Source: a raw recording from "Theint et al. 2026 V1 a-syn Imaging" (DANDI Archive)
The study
Thy1-jRGECO1a mice were injected in V1 with alpha-synuclein pre-formed fibrils, which seed aggregates, or a control solution, then imaged awake through a cranial window over the following months, to ask how cortical alpha-synuclein pathology affects spontaneous and visually evoked neuronal activity.

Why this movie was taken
It is one of many recordings and was not chosen for what it shows; it may be uneventful. Male mouse 122, awake and head-fixed, faces a black screen with no visual stimulus, 7 months after injection; whether fibrils or control is not stated. Upper layers, 102 µm deep. jRGECO1a brightens in neurons and their processes when they fire; it does not report aggregates. Left: fluorescence, fixed contrast. Right: same field, rise above each pixel's 30th percentile in this clip, black 0% to white +60%; faint flickering grain is photon noise. Pixels 1.1 µm. 150 frames, 0.4 s apart, 0 to 59.6 s, cut from a longer recording; each averages 4 raw frames (10 Hz), so faster events are blurred. Rigidly aligned and smoothed; motion in depth and bleaching are uncorrected. The picture may be rotated or mirrored.

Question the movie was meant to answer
What spontaneous activity, if any, occurs in this field, and where, when and how strongly?

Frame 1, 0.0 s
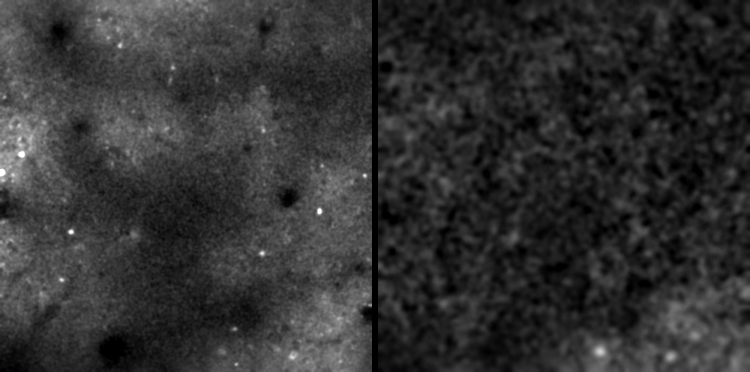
This plane, 102 µm below the surface of V1, lies near the border of layers 1 and 2. The jRGECO1a signal here is mostly neuropil: a dense felt of apical dendrites from pyramidal cells below, plus the axons that contact them. Few cell bodies can be picked out, as faint rings whose dark centre is probably the nucleus. The larger round, dark gaps are probably blood vessels passing through the plane, which lack the indicator. The compact, very bright puncta could be bright stretches of process, lipofuscin, or indicator held in lysosomes, which is known in Thy1-jRGECO1a lines (PMC6181368). They cannot be read as alpha-synuclein aggregates.

When these neurons fire, calcium enters through voltage-gated channels and binds the sensor, which brightens quickly. In V1 cells of anaesthetised Thy1-jRGECO1a mice its signal halves in about 110 to 180 ms (PMC6181368), so a burst can be over within one or two of these 0.4 s frames. With a black screen, any activity should come from internal cortical drive and brain state, such as arousal or movement. The recording asks how that drive appears in this tissue; the treatment is unknown.

At this moment the whole neuropil is modestly raised, by about 9% over its reference, so many axons and dendrites are probably already active together. One corner is raised further and holds two small, brighter spots, the stronger about 60% up. This is probably local activity under way or decaying, although one frame cannot exclude a slight shift in depth.

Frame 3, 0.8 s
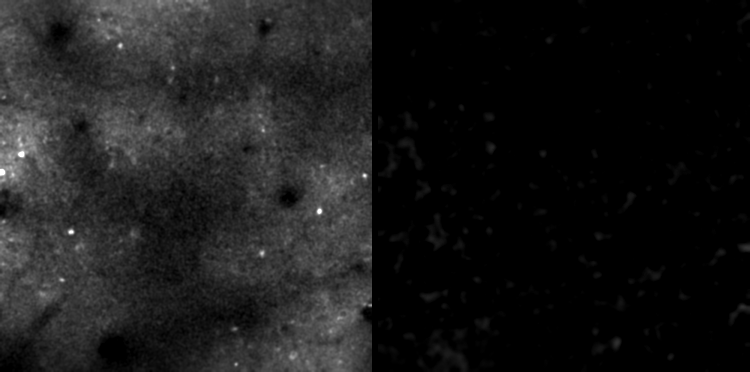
Across the whole neuropil the jRGECO1a signal falls abruptly between 0.4 and 0.8 s, from about 8% above its reference to about 5% below, leaving only faint scattered flecks. Many axons and dendrites probably fell quiet together, as cortical networks do when synchronous drive lapses, and this sensor releases calcium fast enough to follow such a lapse within one frame.

Depth movement explains the fall less well. It should change small structures most, yet the bright static puncta keep their height above the surrounding felt to within a few per cent. The dark vessels look softer mainly because the labelled tissue around them has dimmed. The lower signal therefore probably means less calcium, but a population average this dense cannot show that every process is silent.

The raised corner patch and its spots had already weakened by 0.4 s, before the general fall, which fits a local calcium transient decaying as calcium is cleared. No strong new activity starts here.

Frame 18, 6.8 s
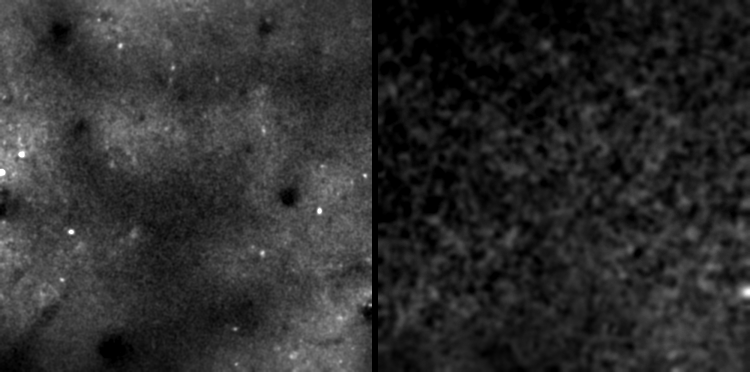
The neuropil moves through weak, spatially uneven swings rather than one shared event. It reaches a low about 11% below reference at 1.2 s, rises by about 6% over reference at 2.4 s, stays slightly raised to 4.0 s and sinks again by 6.0 s. By 5.6 s one corner is already slightly raised, and at 6.8 s the rise is broad and strongest in that half. This staggered pattern fits loosely synchronous firing of many axons and dendrites under fluctuating cortical drive. Static puncta stay steady through it, so depth movement is a poor explanation.

The firmest activity is cellular. Beside the bright puncta at one margin, a ring-shaped profile about 10 µm across brightens from 2.8 s, peaks at 3.6 s some 74% above reference and is nearly gone by 4.0 s. Its size and dark centre fit a small neuronal cell body whose nucleus excludes the indicator. A neighbour brightens over nearly the same time, so two nearby cells or processes may share input. Other spots have their own timing: a profile cut off by the border is bright at 2.0 and again at 4.0 s, a second border spot at 4.4 s, and one beside an edge vessel only at 6.8 s. These are probably separate cells or processes firing, with some doubt at the field's margins.

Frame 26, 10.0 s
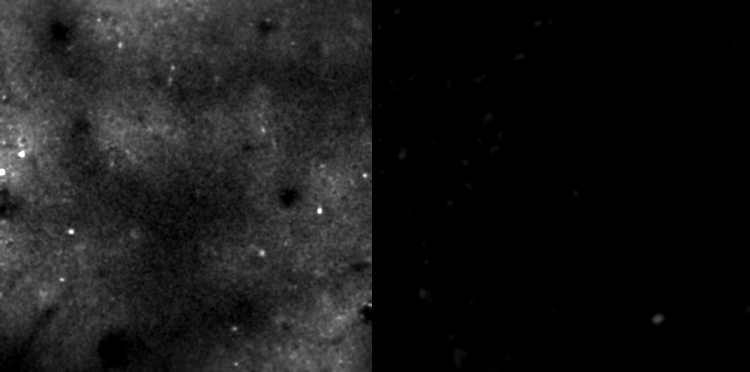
The neuropil goes through two more brief, broad rises, fitting waves of loosely synchronous input to its axons and dendrites. The 6.8 s rise strengthens to about 13% at 7.2 s, fades by 8.0 s and is back at reference by 8.4 s except in one corner. A second rise at 8.8 s is strongest along one side, holds through 9.2 s and ends in a steep fall, to about 9% below reference at 10.0 s. Within the first, small groups of puncta light up in two separate areas, and one member of the larger group is still raised at 8.0 s. These are probably calcium transients in dendrites, axons or small cells. The 6.8 s spot beside the vessel is gone by 7.2 s.

From 9.2 s several other spots brighten in the half with the round vessel, most while the neuropil is still raised, and stand out more as it falls at 9.6 s. Two reach about 60 to 65% over reference. One of these persists, dimmer, to 10.0 s, as a decaying transient would.

The last fall is shared by the whole field while static puncta hold their brightness, so it more probably reflects lower calcium in many processes than movement.

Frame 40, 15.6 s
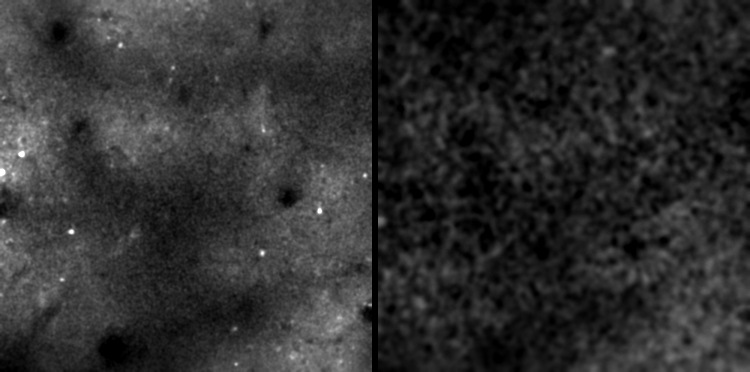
The neuropil goes through two more weak, uneven rises, consistent with fluctuating cortical drive reaching its axons and dendrites. The first begins faintly at 10.8 s in the half away from the 10.0 s spot, peaks at 11.2 s at about 8% over reference, and declines slowly until 13.6 s. The second is patchy at 14.4 to 14.8 s and by 15.2 s already strongest in one corner, becoming broad by 15.6 s while still favouring that corner.

The first rise carries stronger local signals. The 10.0 s spot is gone by 10.8 s, when a nearby one appears, peaks at 11.6 s and fades after 12.0 s. At 11.2 s the ring-shaped cell that fired at 3.6 s brightens again by about 60%, and a spot near another margin rises as much. The same cell being active twice, at the same place, favours repeated firing over something moving through the plane. Along that margin several separate spots then take turns through 13.6 s, none lasting throughout.

The corner rise at 15.6 s is slightly less secure, because the bright static puncta dim a little between 15.2 and 15.6 s, so a small depth shift may contribute there.

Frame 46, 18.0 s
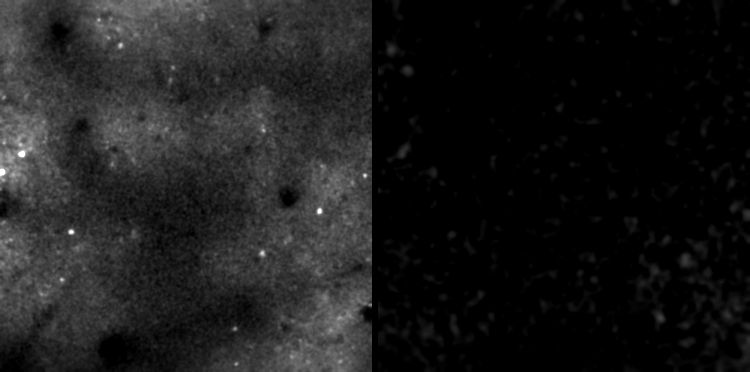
A stretch of process, or a few neighbouring processes and small cells, probably fires at 16.0 s. A row of puncta lights up together near a round vessel, the strongest about 50% over reference, while the corner rise of 15.6 s has weakened, so this signal is not part of a field-wide change. By 16.4 s the row has shrunk to one elongated segment, which is dimmer at 16.8 s and lost by 17.2 s. This fast rise and slower fall fits a calcium transient in a dendritic or axonal branch.

The neuropil then brightens broadly to about 13% at 16.4 s, stays raised at 16.8 s, drops sharply by 17.2 s and is slightly below reference at 18.0 s. An isolated spot, about 50% up, lasts only through the rise. Spots beside bright puncta at one margin strengthen at 17.2 s as the field falls, supporting local activity there.

Static puncta do not change with this fall, so it probably reflects shared input ending in most of the neuropil, although weak firing below this resolution could continue.

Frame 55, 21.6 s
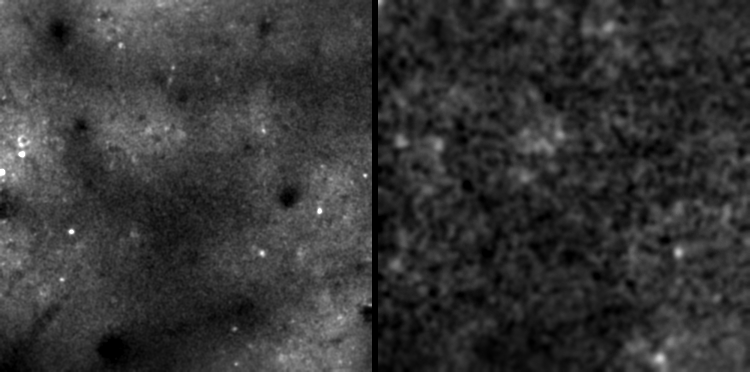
By 21.6 s the neuropil is raised across the whole field, by about 10%, more than at any other point in this interval, as a larger pool of axons and dendrites firing loosely together would produce. It first stays below reference to 18.8 s, rises weakly and broadly by 19.2 s, retreats to a patchy central band at 20.0 s and falls to about 8% below reference at 20.4 s. A new rise begins at 20.8 s, so the strong one builds within about a second. Static puncta stay steady while it builds, which favours calcium over depth movement.

Two compact spots present at 19.6 and 20.0 s vanish by 20.4 s, probably brief transients in single processes or cells. At 21.6 s the rise is uneven, with a patch in the central neuropil and several isolated spots that probably mark local firing.

Beside a bright punctum at one margin a ring with a sharply dark centre brightens by about 35%. It is probably a cell body with indicator excluded from its nucleus. A fainter ring is there before this moment, so the cell was already in the plane and is most likely starting to fire.

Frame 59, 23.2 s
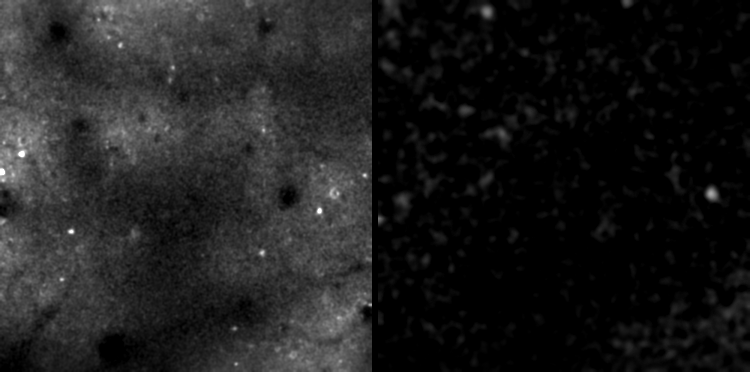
The broad neuropil rise falls by about two thirds within 0.4 s, so the shared activity did not last. A weaker, patchy rise follows at 22.8 s, and by 23.2 s nearly the whole field is just below reference. Three local signals outlast the first fall. The central patch shrinks to a compact spot by 22.4 s and is faint at 22.8 s. A spot near one corner peaks at 22.0 s, about 50% up, and holds through 22.4 s. The ring beside the margin punctum also peaks at 22.0 s, about 45% up, has halved by 22.4 s and is gone by 22.8 s, the course of a calcium transient in a cell body.

At 23.2 s the strongest signal is another ring, roughly 11 µm across, which appeared beside a bright punctum at 22.8 s. Its size and dark centre fit a small layer 2 cell body with indicator excluded from the nucleus. The same place brightened within the row at 16.0 s, and the neighbouring static puncta have not changed, so the cell is more probably firing again than entering the plane.

The final fall is likewise not matched by any change in the puncta, so it probably reflects weaker shared input, though not proven silence.

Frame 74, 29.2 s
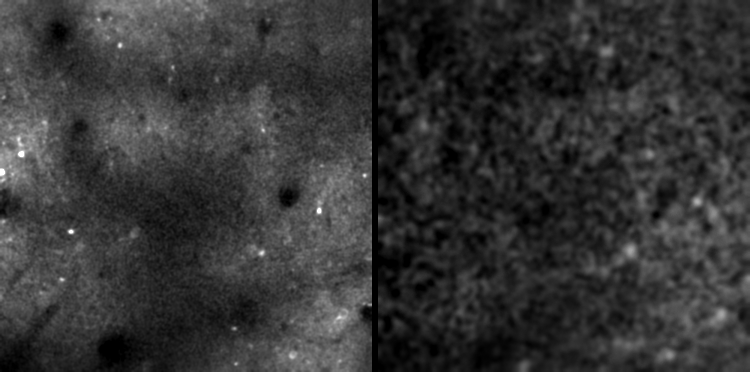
The neuropil shows two more broad rises separated by a fall, again consistent with fluctuating cortical drive, but one corner leads the first. Corner neuropil is raised at 24.0 s while the rest stays near or below reference, together with a local spot there about 50% up. It becomes patchier at 25.2 s, leads again at 26.0 s, and is strongest as the rise spreads field-wide by 26.4 s. That early, confined signal fits local firing, though an uneven shift in depth could mimic it. The rise is weaker at 27.2 s and gone by 28.0 s, and a new one, about 10% at 29.2 s, favours the corner's half.

At 27.2 s the ring-shaped cell among the puncta at one margin is active again, about 55% up, and is gone by 28.0 s. A profile cut off by another edge, bright at 4.0 s, rises by about 60% at 27.6 s and stays partly raised past 28.8 s. Its visible part is an arc, which fits a clipped cell body firing repeatedly.

The 23.2 s ring is gone by 24.0 s and remains absent at 28.0 s, as expected when a brief burst in one cell ends.

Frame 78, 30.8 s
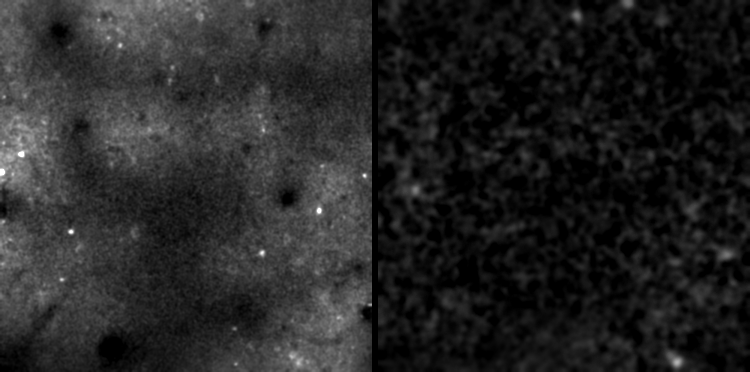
The neuropil's broad rise lasts only through 29.6 s, still favouring the same half, then declines to about 3% above reference by 30.4 s and stays there at 30.8 s. This fits another brief episode of loosely synchronous input ending, here without the deep fall that followed some earlier rises.

Local signals follow their own timing. A small spot near a round vessel is faint at 29.2 s, peaks at 29.6 s about 60% above reference and is barely visible at 30.0 s, as a calcium transient in a single cell or process would be. The clipped profile at the field's edge, active at 27.6 s, brightens again at 30.0 s, becomes the strongest signal at 30.4 s, about 60% up, and dims by 30.8 s. It grows as the neuropil falls, so it is probably independent, repeated firing of one cell.

Near another margin a small round profile fades by 30.4 s, and at 30.8 s a neighbour right beside it brightens by nearly 50%. The neighbour occupies the place that was bright at 24.0 s, and static puncta are steady, so the change is more likely two adjacent cells or processes firing in turn than a depth shift.

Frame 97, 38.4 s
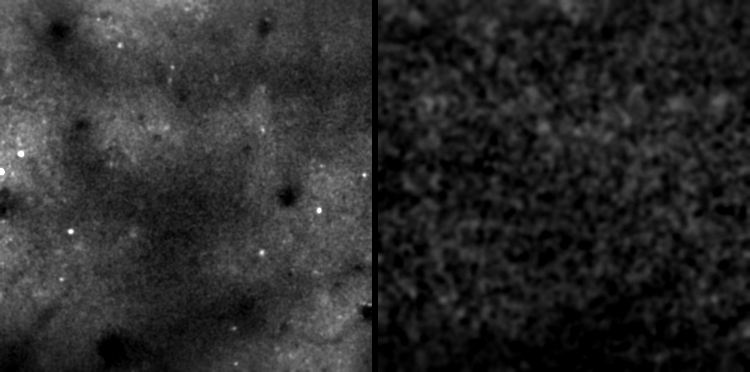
A brief broad rise, about 8%, passes at 32.8 s, and neuropil in one corner outlasts it, standing alone at 33.2 s while the rest is near reference. By 34.4 s a weak broad rise has joined it. As at 24.0 s, this corner follows a course of its own, which favours a local group of axons and dendrites under extra drive. It is also the lowest part of the field at 36.0 s, so uneven depth movement cannot be fully excluded.

At the edge of that corner a compact profile stays active from 32.8 to 34.4 s, peaking at 33.6 s nearly 70% above reference. Lasting about two seconds, far longer than one sensor decay, it probably reflects sustained or repeated firing in one cell or process. A neighbour, at the place of the 30.8 s signal, takes over at 34.8 to 35.6 s.

Beside a bright punctum near the round vessel, a faint ring brightens by 40 to 50% at 32.8, 34.0 and 35.6 s, so one small cell is probably firing repeatedly. Other spots peak at 35.6 s with the field low, one at the field's edge by over 70%, and most are gone by 37.2 s. One re-occupies its 30.8 s position, more likely a process firing again than re-entering the plane.

A new broad rise at 37.2 s leaves one margin by 38.4 s but persists elsewhere.

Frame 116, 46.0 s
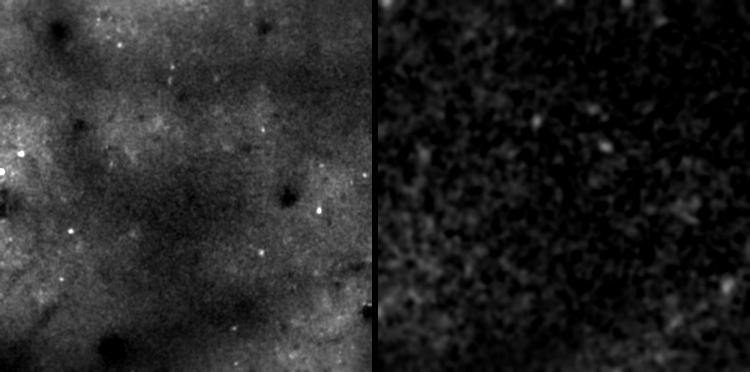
Neuropil activity stays patchy. At 39.6 s one corner is raised with small spots while the rest falls below reference, though at 38.4 s its margin had been among the quietest. This could be a locally driven group of axons and dendrites, though a tilting plane is not fully excluded. The corner rise is gone by 40.8 s, when the spot beside the punctum near the round vessel is active, at the same place as the ring that fired at 32.8 to 35.6 s.

The neuropil brightens at 41.6 s, dips for one frame and brightens again, by about 8%, at 42.4 s. The clipped cell at the field's edge peaks at 41.6 s, more than 70% above reference, the strongest local signal of the interval. At 42.4 s a round profile near one margin rises by about two thirds. It lies apart from the bright puncta there and is probably a cell body firing. The rise and the profile are gone by 43.6 s, when the field drops to about 9% below reference and stays low through 44.4 s. Static puncta are unchanged across this drop, so many processes have probably lost shared input together.

One spot appears faintly at 44.8 s and strengthens by 46.0 s, probably building activity in a single process. Other spots join it over a weak, one-sided rise.

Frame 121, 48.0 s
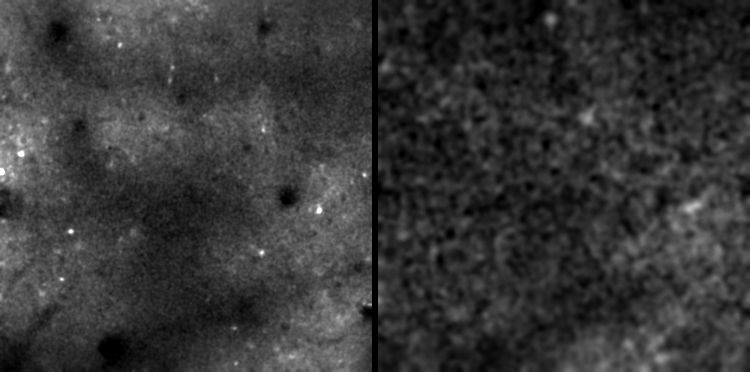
Corner neuropil becomes active before the rest, holds up longer, and is then part of a broader rise, as a local group of axons and dendrites under extra drive might do. At 46.4 s the corner brightens above a weakly raised field, and the spot already there at 46.0 s lengthens. By 46.8 s nearly everything else has dropped about 10% below reference, while the corner stays close to it, joining the low by 47.2 s.

At that point one compact spot stands almost alone, probably a process or small cluster still firing. The fall is abrupt and shared, but the static puncta do not dim with it, so a lapse in shared drive is more likely than depth movement.

The neuropil then climbs about 20 points within 0.4 s, from the lowest level of the interval at 47.2 s to about 8% above reference at 47.6 s. So steep and widespread a rise probably means many axons and dendrites recruited almost at once. By 48.0 s it is strongest toward the corner's side. A short, elongated signal beside the bright punctum near a round vessel becomes the brightest, about 50% up. This lies close to the segment active at 16.0 s, so one branch may be firing repeatedly, although a shift of the punctum could mimic this.

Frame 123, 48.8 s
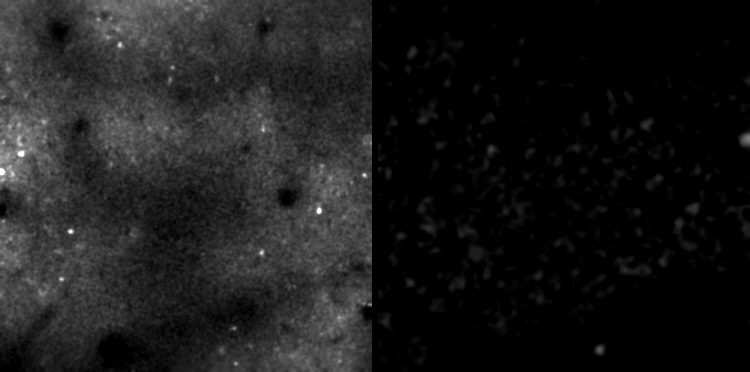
A cell body cut off by the field's edge probably fires strongly here. Barely raised at 48.0 s, it is about 80% above reference by 48.4 s, the strongest local signal so far, and has fallen to about 34% at 48.8 s. It appears as a clipped round profile with a slightly darker centre, and losing more than half its signal in 0.4 s fits calcium clearance read by this fast sensor. At the border, sideways movement could mimic part of it, but the field shifts by less than half a micrometre.

The broad neuropil rise reaches nearly 14% at 48.4 s, more evenly spread than before and with several added spots, then collapses by about 18 points within 0.4 s. One spot near another margin survives the collapse, so probably a single cell or process is still active. The elongated signal near the round vessel persists at 48.4 s but is nearly gone by 48.8 s.

Static puncta keep their brightness across the collapse. The shared input to these axons and dendrites has therefore probably stopped almost together, rather than the tissue having moved out of focus.

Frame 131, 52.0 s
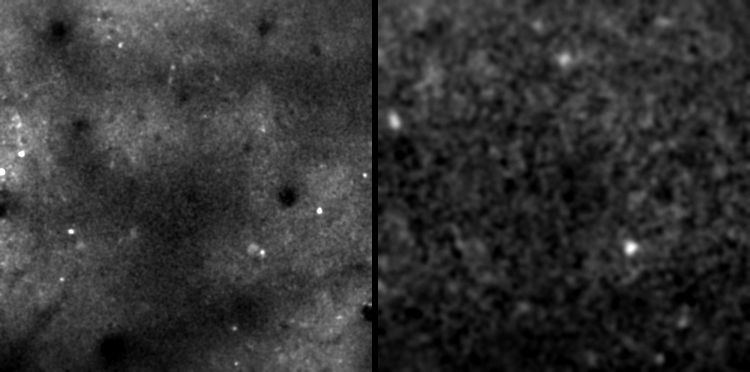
Neuropil activity comes in two broad rises, the second the stronger, consistent with recurring, loosely synchronous drive. The field is low through 49.2 s, while the edge cell keeps fading, as expected if calcium there is being cleared. The field then hovers near reference at 49.6 and 50.0 s, rises field-wide by about 6% at 50.4 s with one spot near the round vessel, and collapses almost completely by 50.8 s. It recovers to reference by 51.6 s and rises sharply to about 9% at 52.0 s.

Several compact signals accompany this last rise. The cell near one corner that was active at 33.6 s brightens by about 50% at 51.6 s, before the neuropil. The ring-shaped cell among the puncta at a margin is faint then and over 50% up at 52.0 s. The strongest is a rounded profile about 13 µm across that rises by two thirds within 0.4 s beside a bright punctum.

That profile is the site of the ring that brightened at 32.8 to 35.6 s and at 40.4 s, so a cell body already in the plane is firing again, now more strongly. The punctum beside it and the other static puncta are unchanged, which argues against a shift in depth.

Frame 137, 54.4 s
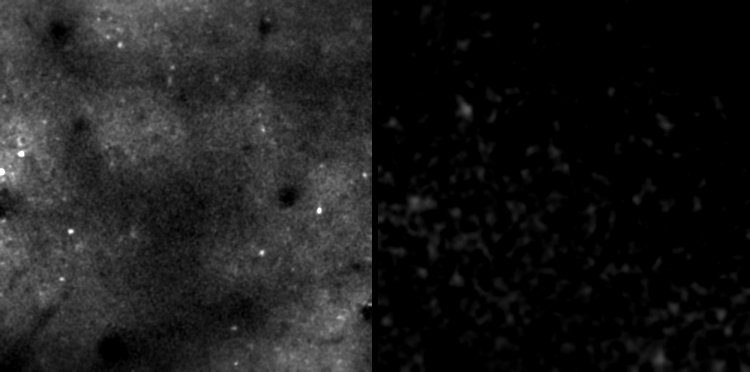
The neuropil's broad rise lasts longer than most, about two seconds, and carries the densest local activity so far, as prolonged loosely synchronous input to axons, dendrites and small cells might do. It is strongest at 52.4 s, about 12%, dips at 52.8 s, recovers through 53.6 s, collapses by 54.0 s and is slightly below reference at 54.4 s. About a dozen compact signals overlap at 52.8 to 53.2 s. One corner joins the 52.4 s peak much less than the rest, so the drive is uneven. The static puncta stay steady through both peak and collapse.

The strongest signal is a profile at the field's edge that reaches about 93% at 52.4 s and falls by half at 52.8 s, probably a clipped cell or process firing, with some doubt at the border. The rounded cell of 52.0 s holds through 52.4 s and fades over the next second while the neuropil around it stays raised, as a decaying transient would.

Near a round vessel a clear ring brightens from 52.4 s, peaks at 53.2 s about 76% up and is gone by 54.0 s: a small cell body firing over about a second. A short elongated segment beside it is clear at 53.2 and 53.6 s, so a neighbouring branch may be active too. The margin's ring-shaped cell briefly outlasts the collapse, then disappears.

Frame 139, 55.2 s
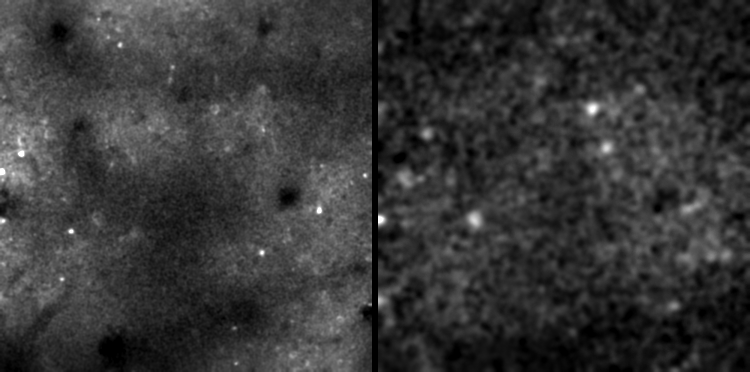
Three small rounded profiles stand out above a renewed neuropil rise at 55.2 s, two of them neighbours and one across the field, each 55 to 75% above reference. Two show a ring with a darker centre, about 10 to 13 µm across, which fits cell bodies with indicator excluded from the nucleus; the third is smaller and may be a thick dendrite or the edge of a cell. None is distinct at 54.8 s, when the neuropil has only begun a weak rise through the field's centre and one side. The rise then becomes nearly field-wide, about 11%, within 0.4 s, as loosely synchronous input could produce, so these cells are probably recruited by the same episode.

The profiles are unlikely to have come into the plane together, because the static puncta scattered through the field do not change brightness at this step.

The profile at the field's edge that fired at 52.4 s is active again, with a different onset: already about 40% up at 54.8 s, it nearly doubles its reference signal by 55.2 s, the strongest of the minute so far. That favours building activity there, although its border position leaves some doubt.

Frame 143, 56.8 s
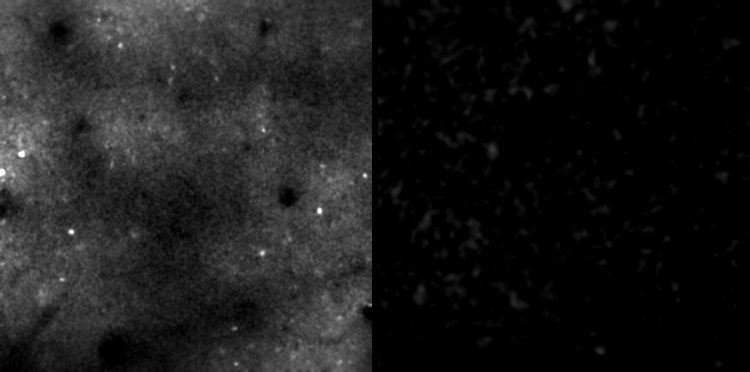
The three rounded profiles do not fade together, as separate calcium transients would not. The two ring-shaped cells have lost about half their signal by 55.6 s, while the smaller profile still rises, to about 65%, and is nearly gone by 56.0 s. The 55.2 s edge signal falls from nearly 100% to about 37% within 0.4 s, fast but within the sensor's reach once firing stops.

The neuropil's broad rise is strongest at 55.6 s, about 13%, persists at 56.0 s, then weakens and collapses by 56.8 s, as another brief spell of loosely synchronous input would. One corner falls first, at 56.4 s, so drive is probably withdrawn unevenly. Static puncta do not change across the collapse, which makes depth movement an unlikely cause.

A compact profile near one margin, faint at 55.2 s, is bright at 55.6 s, peaks at 56.0 s about 90% above reference and decays to a trace by 56.8 s, probably one small cell or process firing. At the opposite border two signals appear: the clipped cell seen earlier at the edge, active at 56.0 s, and a clear ring beside it that peaks at 56.4 s about 64% up, probably another cell body.

